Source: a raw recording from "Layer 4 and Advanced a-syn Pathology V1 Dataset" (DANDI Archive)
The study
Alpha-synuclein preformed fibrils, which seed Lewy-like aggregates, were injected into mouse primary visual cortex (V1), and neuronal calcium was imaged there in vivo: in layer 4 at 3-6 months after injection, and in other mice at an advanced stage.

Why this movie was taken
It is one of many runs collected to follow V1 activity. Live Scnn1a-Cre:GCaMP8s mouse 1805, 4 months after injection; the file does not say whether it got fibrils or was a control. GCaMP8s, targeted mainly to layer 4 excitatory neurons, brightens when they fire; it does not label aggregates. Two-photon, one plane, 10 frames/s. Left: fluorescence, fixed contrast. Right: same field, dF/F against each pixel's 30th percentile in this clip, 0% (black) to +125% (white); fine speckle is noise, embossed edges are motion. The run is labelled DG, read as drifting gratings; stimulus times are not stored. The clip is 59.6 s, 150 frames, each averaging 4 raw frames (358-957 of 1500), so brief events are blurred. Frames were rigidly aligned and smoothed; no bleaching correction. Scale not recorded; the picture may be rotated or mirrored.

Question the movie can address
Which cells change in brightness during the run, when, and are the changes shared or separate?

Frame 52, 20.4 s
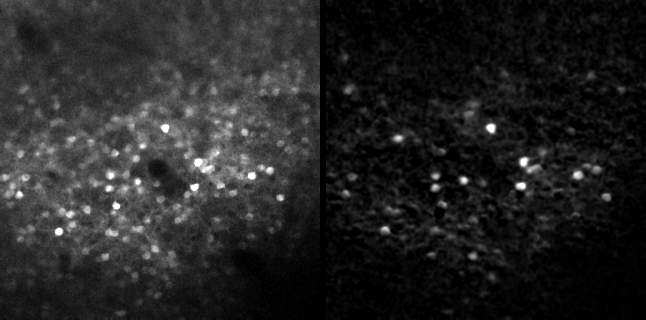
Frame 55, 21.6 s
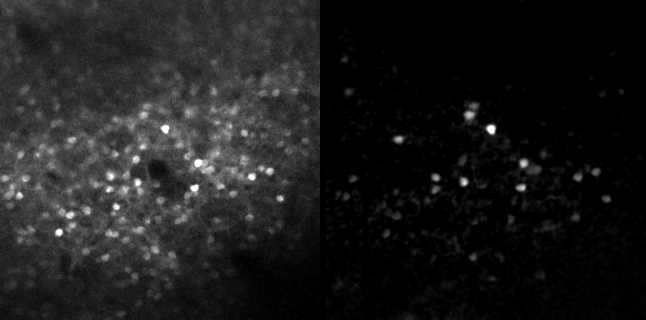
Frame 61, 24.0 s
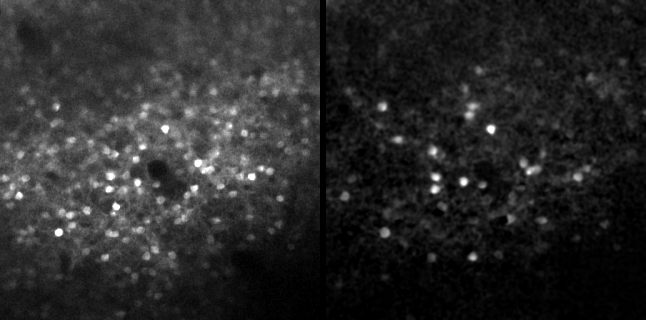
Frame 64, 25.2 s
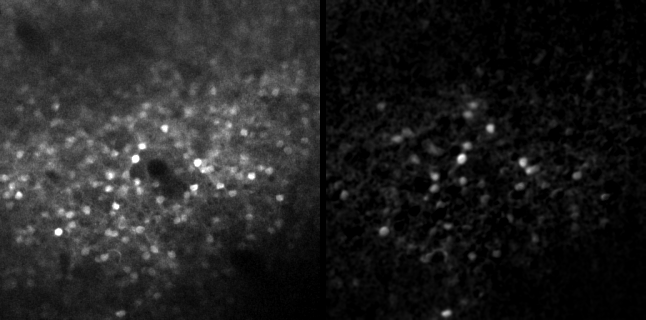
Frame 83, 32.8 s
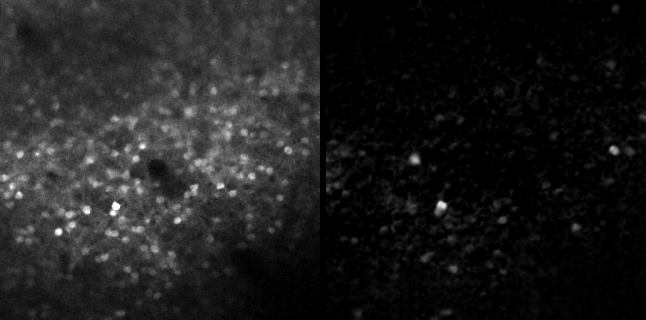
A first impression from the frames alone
A similar multi-neuron ensemble returns about 20 s later. Seen: about six somata that make up much of the pattern at 20.4-24.0 s occupy matching positions in the active pattern at 43.2-44.0 s. A further soma touching the vessel, the strongest cell at 25.2 s, is strong again at 40.8-45.6 s. The notes treated the two episodes as separate recruitments. Between them, around 28.8-37.2 s, a mostly different set dominates. Established: V1 cells with similar tuning or common input can be recruited repeatedly as groups. Inference: this may be a repeated grating or a spontaneously replayed ensemble. It qualifies the reading that changing subsets simply replace one another.

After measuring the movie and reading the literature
Many of the same visual neurons activate twice
In one recording from a mouse's visual cortex, 13 of the 21 nerve cells that were bright at about 20-25 s were bright again about 20 s later and quiet in between, most likely because a similar visual pattern returned, although the stimulus record needed to test this is missing.

In one layer-4 recording from mouse visual cortex, 13 of the 21 neurons active at about 20-25 s are active again at about 43-45 s. None of the 21 is among the 8 cells that lead the middle interval. This is one recurrence in one clip.

The observation is real. Chance predicts 3.4 shared cells, and the excess holds at every threshold from 0.15 to 0.5. The population patterns correlate at +0.47, against -0.25 +/- 0.06 when each cell's trace is shifted in time, and the same when shifts respect a 4-s cycle. A search blind to the reader's choice picks this pair first, also after removing slow drift. Footprints coincide within 1 px, and the match survives regression of motion and focus proxies. Averaging, baseline and clipping could distort amplitudes but not make two cell-specific episodes. The match is partial: 8 cells do not return, 10 of 23 are new, the ten highest-scoring cells do not overlap, and onsets are spread over several seconds. With cells that ever clip excluded, only 3 shared cells remain, though the correlation stays at 0.40.

The cause is untested. The needed test, alignment to stimulus times, cannot be run because they are not stored. A substitute across movies found no common stimulus order, and the 4-s phase is not significantly aligned to recording start. In favour of visual drive, a 4-s rhythm is the strongest neuropil frequency in 6 of 6 clips from four mice and is not explained by lateral motion. I infer that it is the grating schedule. It is shared by most active cells, so it shows pacing rather than singling out this group. The first episode spans two such cycles, so a simple repeat would need two similar gratings in succession. Repeated drive of similarly tuned cells remains the simplest account; behavioural state and internally generated activity are not excluded.

Distant look-alike states appear in 5 of 5 other movies, but in 3 of 5 after drift removal. Whether this same group persists a month later could not be judged. Nothing here bears on alpha-synuclein, since treatment is unknown.

Recurring visually evoked ensembles are established in layer 2/3 (PMC8376248), and population-vector matching across grating repeats is standard (PMC4040453). No paper from this dataset was found. The first reader's correction stands: active subsets do not simply replace one another, since one largely returns. That is ordinary behaviour for tuned cortex under repeating stimuli, so interest is low.

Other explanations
1. Shared behavioural state (running, arousal) recruiting a subset, about 14%. For: sharpness index r=0.48 with the ensemble; staggered onsets. Against: lateral motion r=-0.18 and 0.05; only 18% of 221 cells exceed dF/F 0.15 in either episode; overlap survives regression of motion proxies. No running or pupil data, so untested.
2. Internally generated ensemble not tied to the stimulus, about 12%. For: A outlasts one 4-s cycle, onsets staggered, no shared stimulus order found. Against: 4-s pacing in shared cells and neuropil. Not excluded.
3. Focus shift or motion, about 2%. Quiet cells change little; centroids agree within 1 px.
4. Chance overlap of slow traces, <1%. Rejected by fixed-window, 4-s-locked, blind and detrended surrogates.
5. Alpha-synuclein-driven synchrony, about 1%. Treatment unknown, no identifiable control.
PROCESSING: 4-frame averaging (0.4 s) blurs order but cannot create two episodes 20 s apart; the 30th-percentile baseline is one constant per cell; contrast clipping flattens peaks; rigid alignment does not explain cell-specific change. The excerpt (600 of 1500 raw frames) means further or missing recurrences cannot be seen.

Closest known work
Nearest: PMC8376248 (opened at passages): recurring spontaneous and visually evoked ensembles in mouse visual cortex, found with circular-shift surrogates, stable up to 46 days. Same: a group that recurs in a visual run, shift-based null. Differs: layer 2/3, GCaMP6, known stimuli, many repeats. Left as new: only that one such recurrence is seen in a Scnn1a layer-4 GCaMP8s clip of unknown treatment, which adds no principle.
PMC4040453 (opened): V1 population responses to 8 directions x 10 repeats, template matching, an example cell responding to both directions of one orientation; same mechanism as favoured. Differs: anaesthetised, OGB, stimulus known.
PMC7092962 (opened): about 90% of neurons in the layer-4 plane respond to gratings; does not address group recurrence within a run in the passages read.
PMC5519560 (opened): neuropil responses to gratings more reliable than somatic ones, layer 2/3.
PMC6971207 (opened): Scnn1a layer-4 endoscopic imaging with repeated gratings.
PMC8643497 (opened): fibril-seeded mice, raised correlations in S1 layer 2/3 during whisking, no difference when stationary.
PMC11015011 (not opened, abstract): ensembles activated or inactivated by visual stimuli.

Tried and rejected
- First blind-pair search gave p=0.43, an artefact of circular joining; fixed in a check.
- Common stimulus order across movies: none; offsets -5 to +5 scatter between -0.13 and 0.17.
- A fixed 16-24 s repeat across movies: mean residual similarity 0.02-0.06, carried by some clips, not tested for significance.
- Recurrence in every other movie: did not survive detrending in other3 and other5.
- A 4-s rhythm special to the ensemble: not supported, it is equally common in all active cells.
- Persistence at 5 months: 28 of 144 cells matched; shared cells 0.46 v random 0.35, p=0.27; pairwise structure r=0.07, p=0.17; within-movie positive control r=0.25, p<0.001. Inconclusive.

